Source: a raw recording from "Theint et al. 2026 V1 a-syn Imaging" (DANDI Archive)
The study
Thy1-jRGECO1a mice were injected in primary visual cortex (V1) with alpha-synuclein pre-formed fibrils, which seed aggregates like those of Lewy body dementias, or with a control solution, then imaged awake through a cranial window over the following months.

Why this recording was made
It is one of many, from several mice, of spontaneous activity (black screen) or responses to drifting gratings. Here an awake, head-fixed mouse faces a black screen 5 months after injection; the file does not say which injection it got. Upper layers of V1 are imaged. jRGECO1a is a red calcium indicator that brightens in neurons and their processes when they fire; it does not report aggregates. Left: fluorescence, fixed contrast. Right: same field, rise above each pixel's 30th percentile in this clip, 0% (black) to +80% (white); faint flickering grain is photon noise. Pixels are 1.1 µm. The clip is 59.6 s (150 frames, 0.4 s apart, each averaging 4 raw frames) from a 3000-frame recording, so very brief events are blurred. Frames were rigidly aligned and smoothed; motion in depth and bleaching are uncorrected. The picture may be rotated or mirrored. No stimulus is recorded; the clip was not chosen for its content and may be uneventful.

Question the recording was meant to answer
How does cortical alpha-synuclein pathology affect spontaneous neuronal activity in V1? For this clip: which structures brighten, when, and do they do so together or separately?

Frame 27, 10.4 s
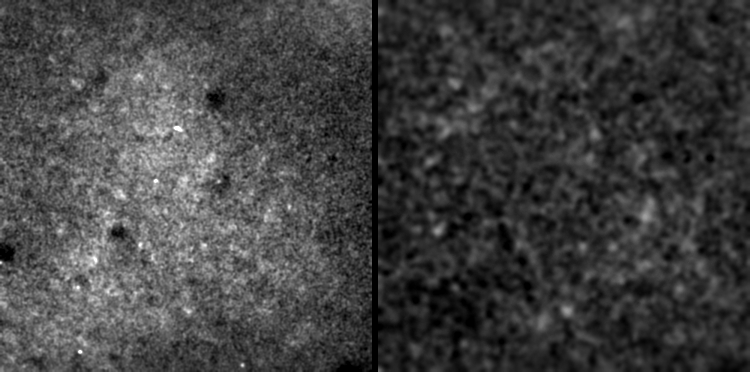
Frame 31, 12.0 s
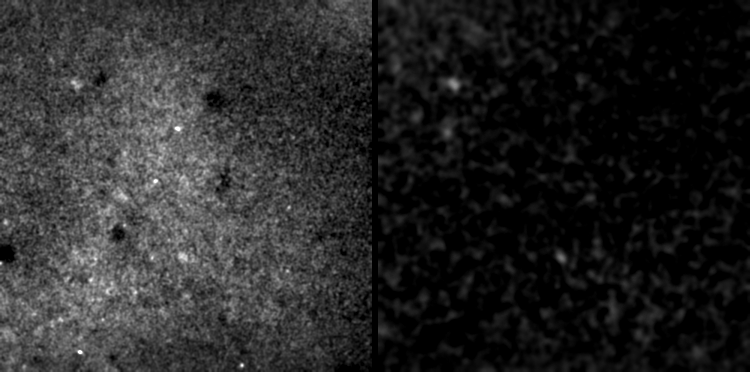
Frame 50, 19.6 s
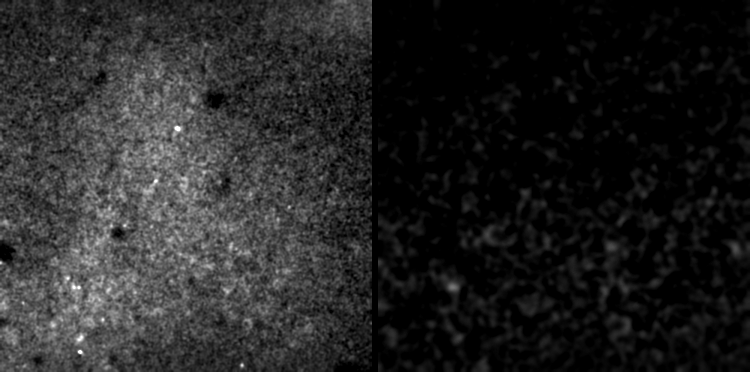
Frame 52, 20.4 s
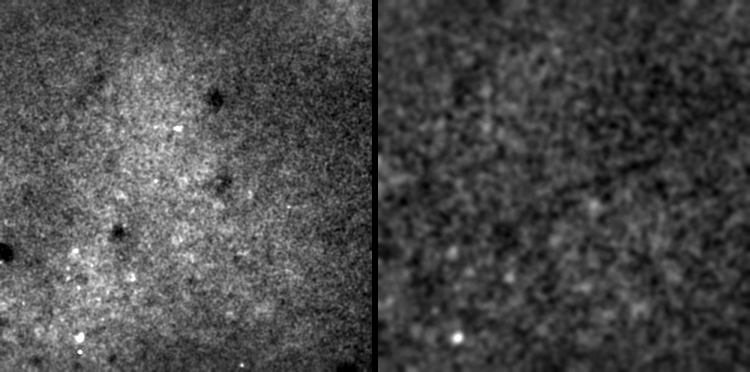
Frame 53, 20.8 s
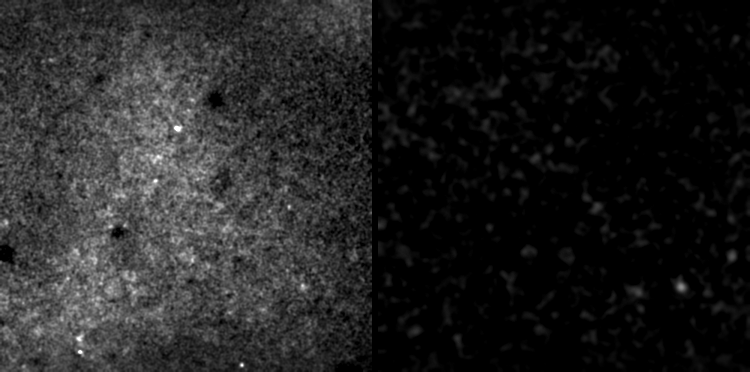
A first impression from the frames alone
The same neighbouring pair fires in two shared bouts ten seconds apart, with the lower cell outlasting the upper both times. Seen: the two structures bright at 11.6 s occupy the same places as the pair at 22.0 s, a link the notes do not make. In both bouts the lower cell is the one left a frame later (12.0 and 22.4 s). The upper cell is raised alone before the second bout (21.6 s) and faintly raised alone at 8.4 and 10.0 s. A lower-right cell is bright at 11.6 s and again, in the same place, at 22.4 s. The pair does not stand out in other shared rises such as 6.0, 20.4 and 43.2 s. Inference: this could be a small ensemble reactivated with a repeated internal order, through shared input or direct coupling, against the summary's near-zero residual correlation between cells. Two occurrences can still be chance.

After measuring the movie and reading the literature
Two neighbouring neurons fire together twice
Two side-by-side nerve cells in a mouse's visual cortex lit up together twice ten seconds apart, but each also fired alone and no fixed order was found, so one minute of recording cannot tell a small cell group from coincidence.

The decisive test, the pair's behaviour over all 3000 frames at full rate, cannot be run here, and the only same-field movie has too few events to refute the pair. So the ensemble reading is neither supported nor excluded.

What is seen is solid. Two separate cell bodies about 20 µm apart brighten together at 11.6 s and 22.0 s; a third cell joins both times, one frame late in the second bout. Peaks are 5-8 robust SD after local background removal. But 3 of the upper cell's 5 events lack the lower cell, and 1 of the lower cell's 3 lacks the upper, including 54.0 s, which the first reader missed.

Is it more than coincidence? The answers conflict. Searching all 8,128 pairs, one as strong as this arises in 60% of shuffles that keep each cell's and each frame's event counts. The correlation, 0.32, ranks 163rd and vanishes outside the bouts. Against coincidence, the pair named in advance would be unusual (0.6-1%; 6% with one frame of tolerance). Among neighbours alone, a pair as strong arises in 3.8% of shuffles, and 2 of 173 neighbour pairs repeat against 0.4 expected, P=0.05, although total neighbour coincidences are ordinary, 14 against 11.9. Over the field, 22 pairs repeat against 10 expected; this excess also appears in 2 of 4 other movies, one of them the grating movie where stimuli may cause it. Some grouping exists; whether this pair belongs to it is open. I put coincidence at about 65% and a loose group with shared input at about 28%.

The repeated order is weaker. Both cells peak in the same frame 2 of 2 times. The lower cell is clearly the one left in 1 of 2 bouts; in the other both stay raised and fall together. A lone event of the lower cell has a similar tail (0.55 against 0.58 of peak), so a tail needs no partner. It is not shown to be a fixed trait: three events only, the upper cell's tails vary from 0.06 to 0.66, and tails do not differ between cells overall, P=0.39.

Processing matters. Averaging four raw frames into 0.4 s makes events up to 0.4 s apart look simultaneous and hides order, with an indicator half-decay of 110-180 ms. Display clipping at 22.0 s distorts amplitude and tail there. A one-minute excerpt gives two events. Single-plane imaging, not a projection, with solo events, makes a merged cell unlikely; motion in depth is uncorrected.

In the grating movie the upper cell fires twice and the lower and third once each, never together; even a pair joining two times in three would give that a third of the time.

The nearest paper opened, on V1 ensembles, already describes coactive groups; only this example would be new. The injection is unknown and the preprint could not be read, so nothing here bears on alpha-synuclein.

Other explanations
1. Small group with shared input (about 28%). For: every item under AGAINST above; A, B, C and D recur together; B-D r=0.50, rank 15. Against: whole-field search P=0.60; solo events; r near 0 outside bouts; pair correlations hardly carry over to gratings (r=0.10). 2 of 22 repeated pairs also coincide in gratings v 1.1% base rate, slightly for a lasting grouping in general, but A-B is not shown to be one of them.
2. Direct coupling with a repeated order (under 3%). A and B peak in the same 0.4 s frame 2 of 2 times; onset differs in 1 of 2 (A up at frame 55); the lag is not measurable here.
3. 'Outlasting' as a fixed trait of B: NOT established. For: B keeps 0.55-0.58 of its peak at frame 30 and at its solo event 136, so a tail needs no partner. Against: n=3; frame 56 ratio 0.93 is distorted by clipping; A's tails range 0.06-0.66, overlapping B's; tails across 293 events do not differ between cells, permutation P=0.39.
4. Crosstalk or one split cell (under 2%): solo events leave the neighbour at baseline.
5. Motion, focus or display (about 3%): local subtraction leaves 5-7 SD peaks; motion in depth is uncorrected.

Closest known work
Nearest: PMC8376248 (passages opened). Same: coactive ensembles in spontaneous activity of awake mouse V1 layer 2/3, some seen in a single session only. Differs: significance-tested coactivity across days, GCaMP, no fibrils. What is left as new: nothing beyond this particular pair.
PMC4338011 (passages opened): awake V1 spontaneous pair correlations, mean r=0.023, weakly higher for near cells; no repeated bouts of a pair in the passages read.
PMC8643497 (passages opened): striatal fibril seeding, S1; pair correlation unchanged at rest, raised during whisking.
PMC6181368 (passages opened): Thy1-jRGECO1a half-decay about 110-180 ms, so a one-frame tail says little about order.

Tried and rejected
The test that the ensemble claim needs most, all 3000 frames at full rate, could not be run: only this excerpt is available. Circular shifts ignore field-wide events and the choice among 8,128 pairs. A first count-preserving shuffle (86 expected v 76 seen) split long events and overstated chance; replaced by one event per bout. Ring including the neighbour gave r=0.14, excluding it 0.32. Similarity of frames 30 and 56 was 0.31, in the top 1.7% of frame pairs; 0.22 without A, B, C, still just above the 95th percentile (0.19), and 0.13 for frame 57, below it. My earlier claims, that the pair is 'by chance' and that the tail is a habit of the lower cell, were too strong and are withdrawn. Only rec_16235755 shows the same field (match 0.93 v about 0.13), so the mouse's other spontaneous recording cannot test the pair.

